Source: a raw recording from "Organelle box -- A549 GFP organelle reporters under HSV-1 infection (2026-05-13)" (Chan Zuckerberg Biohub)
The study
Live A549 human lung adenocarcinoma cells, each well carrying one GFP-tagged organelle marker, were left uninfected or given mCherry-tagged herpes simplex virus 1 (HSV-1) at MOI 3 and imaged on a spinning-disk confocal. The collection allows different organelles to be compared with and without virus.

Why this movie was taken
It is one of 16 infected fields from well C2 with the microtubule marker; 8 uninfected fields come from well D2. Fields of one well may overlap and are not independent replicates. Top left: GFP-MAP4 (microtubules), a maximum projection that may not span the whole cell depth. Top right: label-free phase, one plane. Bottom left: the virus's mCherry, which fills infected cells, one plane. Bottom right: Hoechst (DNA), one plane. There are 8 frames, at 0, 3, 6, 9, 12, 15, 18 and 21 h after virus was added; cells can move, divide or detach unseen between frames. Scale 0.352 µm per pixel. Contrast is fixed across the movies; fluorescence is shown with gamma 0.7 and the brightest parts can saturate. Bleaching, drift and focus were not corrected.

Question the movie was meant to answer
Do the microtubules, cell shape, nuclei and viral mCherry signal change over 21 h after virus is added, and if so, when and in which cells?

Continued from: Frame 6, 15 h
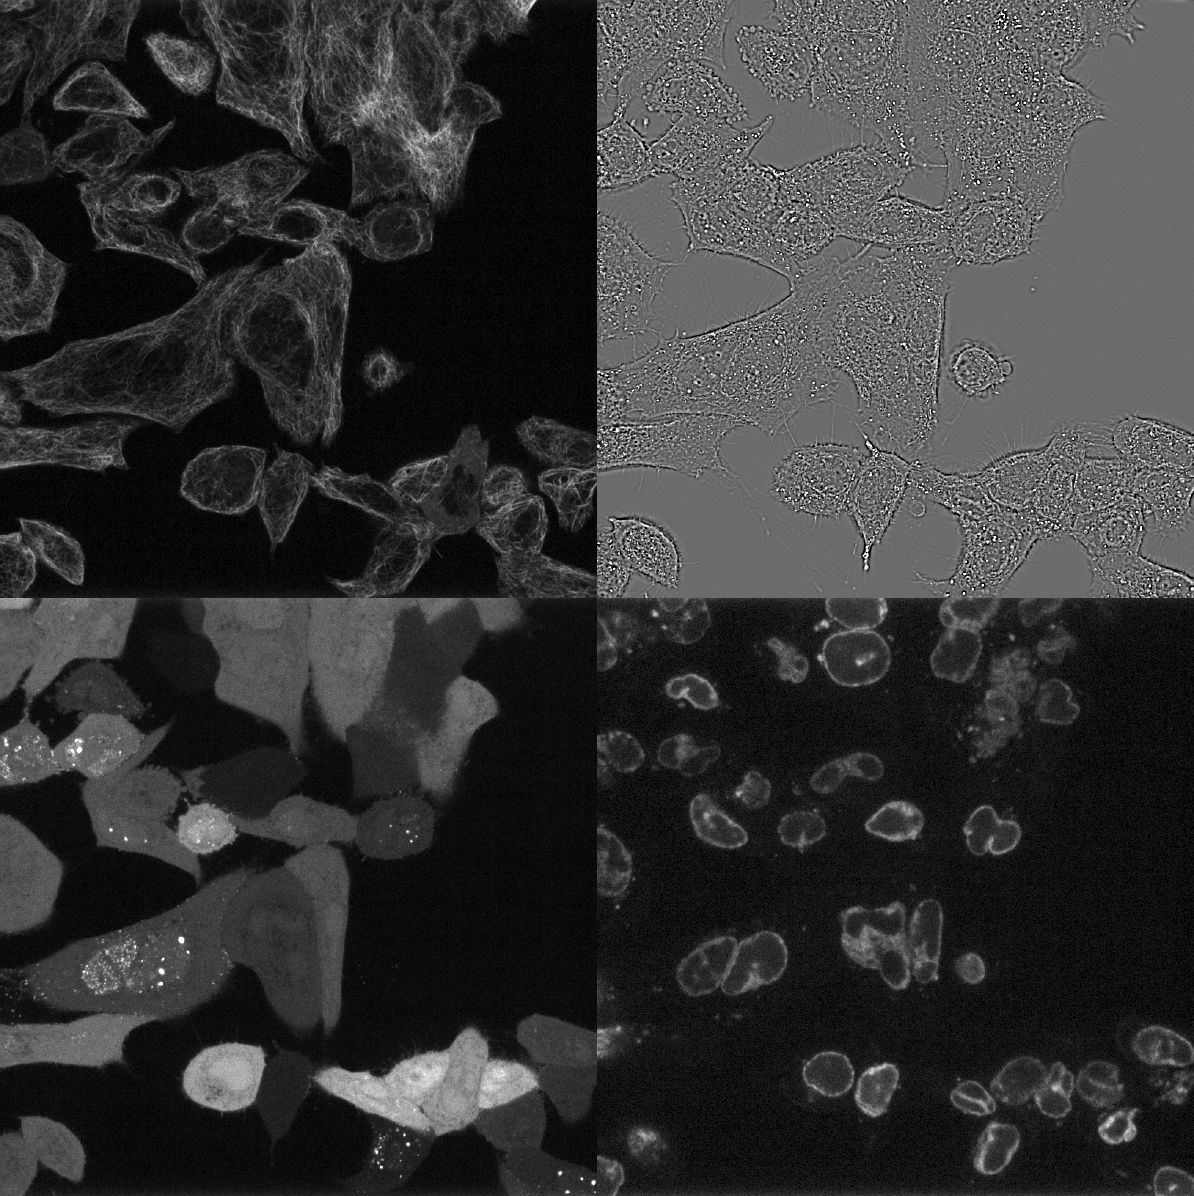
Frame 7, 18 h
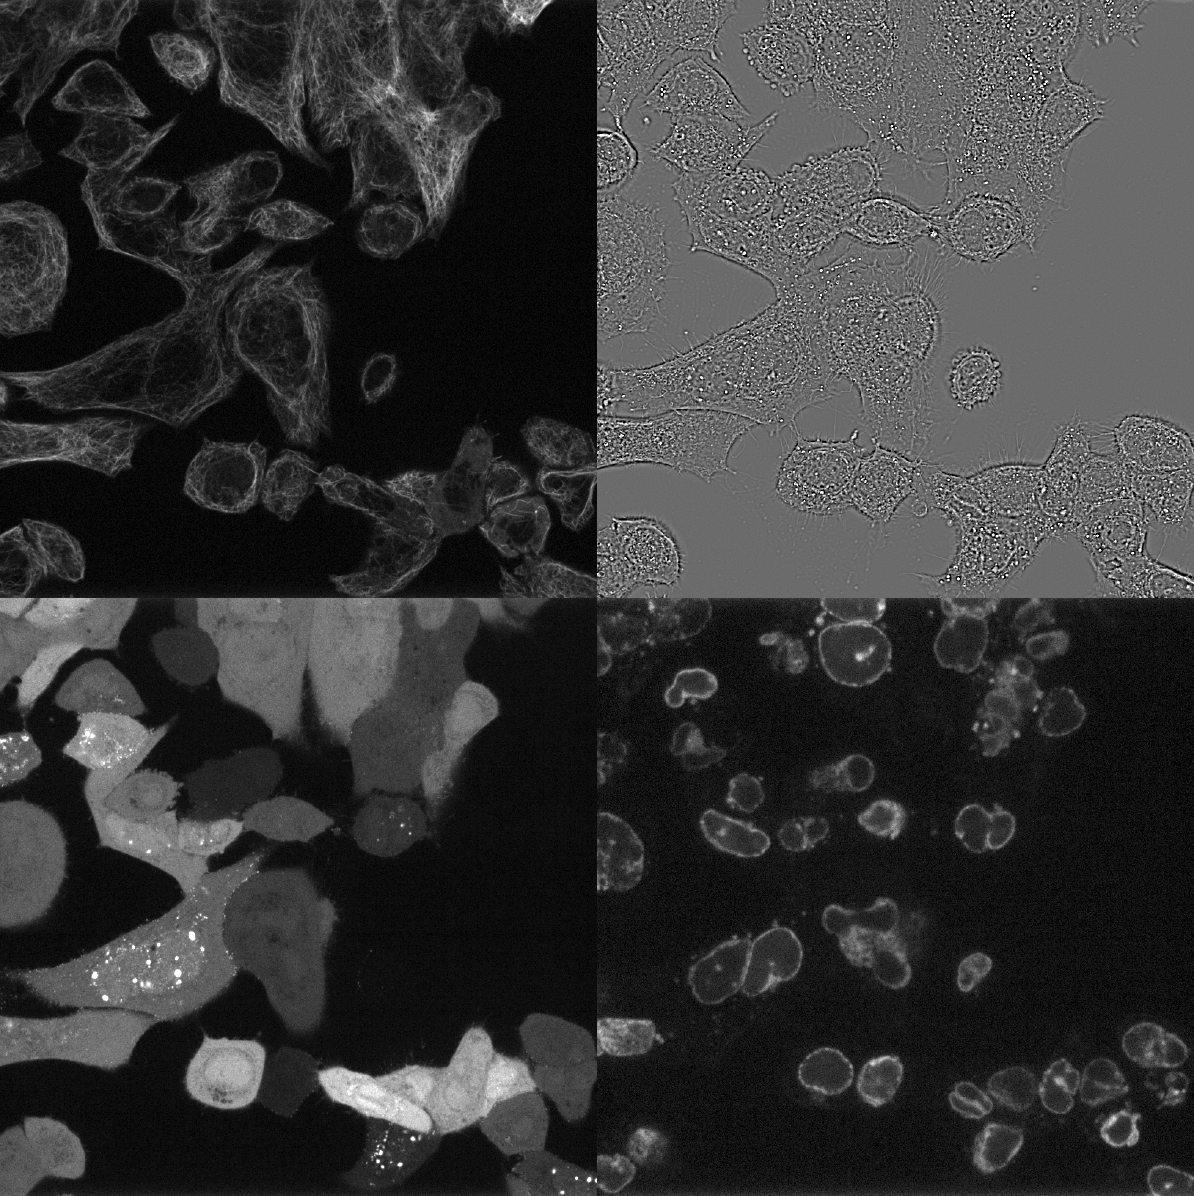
Infected cells are now losing their grip on the substrate and on each other, while most microtubule networks survive. The elongated cell beside the large central one has left its spread position: its long arms and in-focus slender nucleus are gone, and phase shows a rounded contour with radiating retraction fibres. It has probably rounded up against the central cell rather than detached, since blurred Hoechst and a sliver of mCherry at its former brightness remain there. Neighbours in the upper sheet have contracted until thin threads join them, and its puncta-rich, hazy cell has shrunk.

The spread cell instead keeps its shape and filaments as its diffuse mCherry roughly doubles. Over its left nucleus, the densely packed fine puncta have thinned out and larger ones stand out over both nuclei and around them, perhaps by coalescence or trafficking; one optical plane cannot settle their compartment. A wedge-shaped upper cell has brightened just as steeply.

The rounded bright upper-sheet cell looks flatter and slightly dimmer, so part of its earlier brightness may have been thickness. The hazy lower cell has not recovered filaments, the free-edge cell's network is now a rim around dim haze, and hollow nuclei persist.

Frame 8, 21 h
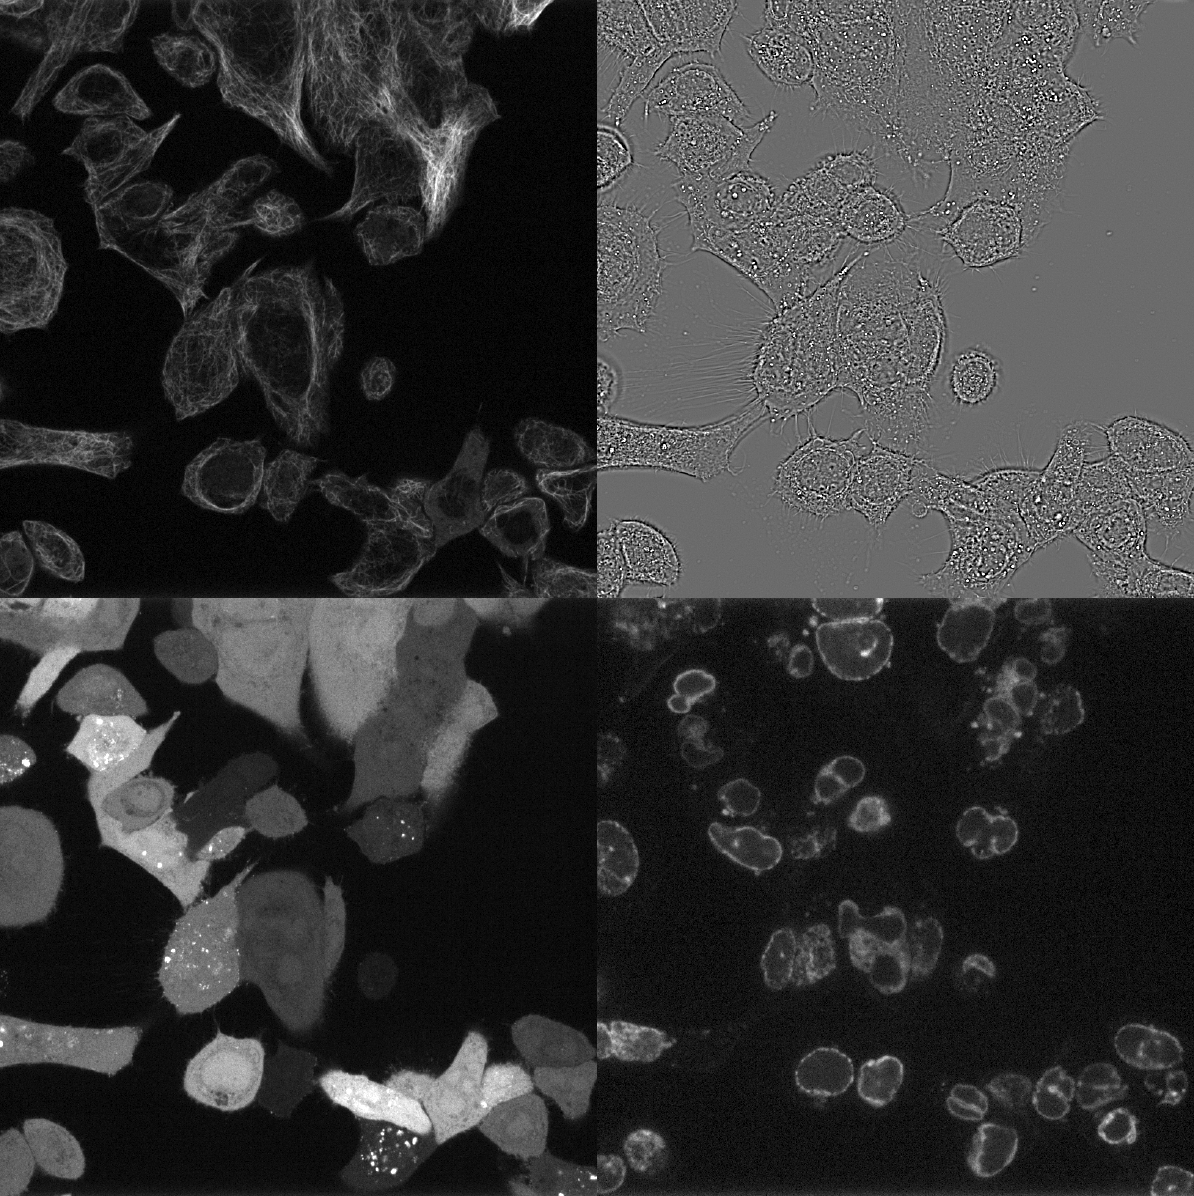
Late infection is now costing even the best-spread cell its adhesion, though not its microtubules. The puncta-bearing spread cell has pulled in its long arm and rounded against the central cell, leaving a fan of retraction fibres on the bared substrate. Its filaments now curve through a compact body, so contraction or failing adhesions probably drove the collapse rather than lattice loss. Its two nuclei are squeezed together, one mottled rather than rimmed, and its puncta are smaller and more scattered. The sheet as a whole has shrunk to about 42% of the field.

A slender mCherry-positive cell with parallel bundles and its own nucleus again flanks the central cell. It is probably the elongated cell, re-spread, which argues against detachment. The small blebbing cell now has faint mCherry and a Hoechst crescent around a dark interior, so infection may underlie its rounding, although a focal shift could also reveal them.

Reporter expression has nearly levelled off in the broad upper and central cells, but the wedge-shaped upper cell and its neighbour still brighten; a few cells stay dim despite hollow nuclei. Microtubule fates diverge further: the hazy lower cell still lacks clear filaments and a second lower cell beside it is fading to haze within a filament rim, while the contracted process at the free edge now holds the field's densest bundle.

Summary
HSV-1 turns cells, which rely on microtubules for transport and shape, into sites of viral production; here that takeover was unsynchronised. At 0 h the A549 cells formed a spread sheet with dense MAP4 filaments, textured nuclei and no mCherry. The sheet held its area until 3 h, then fell from 73% of the field to 58% by 6 h and 42% by 21 h, while two uninfected fields spread from about 55% to over 90% and divided. mCherry was clear in a few cells at 6 h, filled about 40% of the cell area at 9 h and nearly 90% at 12 h, and strengthened in many until 21 h. Hoechst rims around dark nuclear interiors appeared with it at 6 h and spread to most nuclei by 12–15 h, probably because replication compartments displaced chromatin, as known from other work (PMC6832731). Most microtubule networks survived, curving around nuclei or along margins; clear filament loss was limited to a few cells, starting at 12 h. Many cells became compact and some broad cells stayed spread. One large cell extended at 15 h, then rounded by 21 h, leaving retraction fibres.

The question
The movie largely answers it. All four features change. mCherry is at or near background at 0 and 3 h, appears at 6 h in the free-edge cell and lower group, and involves most cells by 12 h. Hollow nuclei first appear at 6 h and predominate by 12–15 h; two uninfected fields show none. Retraction starts between 3 and 6 h, including in cells without mCherry. The uninfected fields do the opposite, and two sister infected fields retract too, so it goes with the infected well, though one well per condition cannot exclude a well effect and single mCherry-negative cells cannot be called infected. Bundles and beaded borders alone do not mark infection. Filament collapse is rare: one lower cell from 12 h, an upper cell from 15 h, and a second lower cell and the free-edge cell partly by 18–21 h. This is milder than the complete dismantling reported in other cells (PMC2882321) and closer to reported bundling around the nucleus (PMC7948757). No mitosis is seen here. Three-hour gaps, single planes, Hoechst fading and uncertain cell identities limit the rest.

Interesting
1. Nuclear remodelling is poorly matched to reporter level. The small cell beside the bright round lower cell has a hollow nucleus from 12 h yet stays at about a tenth of its neighbour's mCherry through 21 h. Replication may outrun reporter expression, or expression may be restrained. Moderately sure; track cells with ICP8 staining and viral DNA labelling.

2. mCherry puncta stand out in several cells: the spread cell (12–21 h), the free-edge cell and a lower cell whose puncta enlarge by 21 h. In the spread cell they lay over the right nucleus at 12 h and packed the left at 15 h, as both hollowed, which suggests a nuclear site; others could be aggregates or lysosomal reporter. The puncta are clear, their nature is not; use z-stacks with lamin, LAMP1 and capsid markers.

3. One lower cell loses MAP4 filaments by 12 h but remains attached through 21 h, while the spread cell rounds with filaments intact, and a process at the free edge packs its filaments into the field's densest bundle. Lattice loss and rounding may therefore be separable. Moderately sure, from few cells; combine tubulin and adhesion labels with traction measurements, which would also show whether MAP4 merely detached.

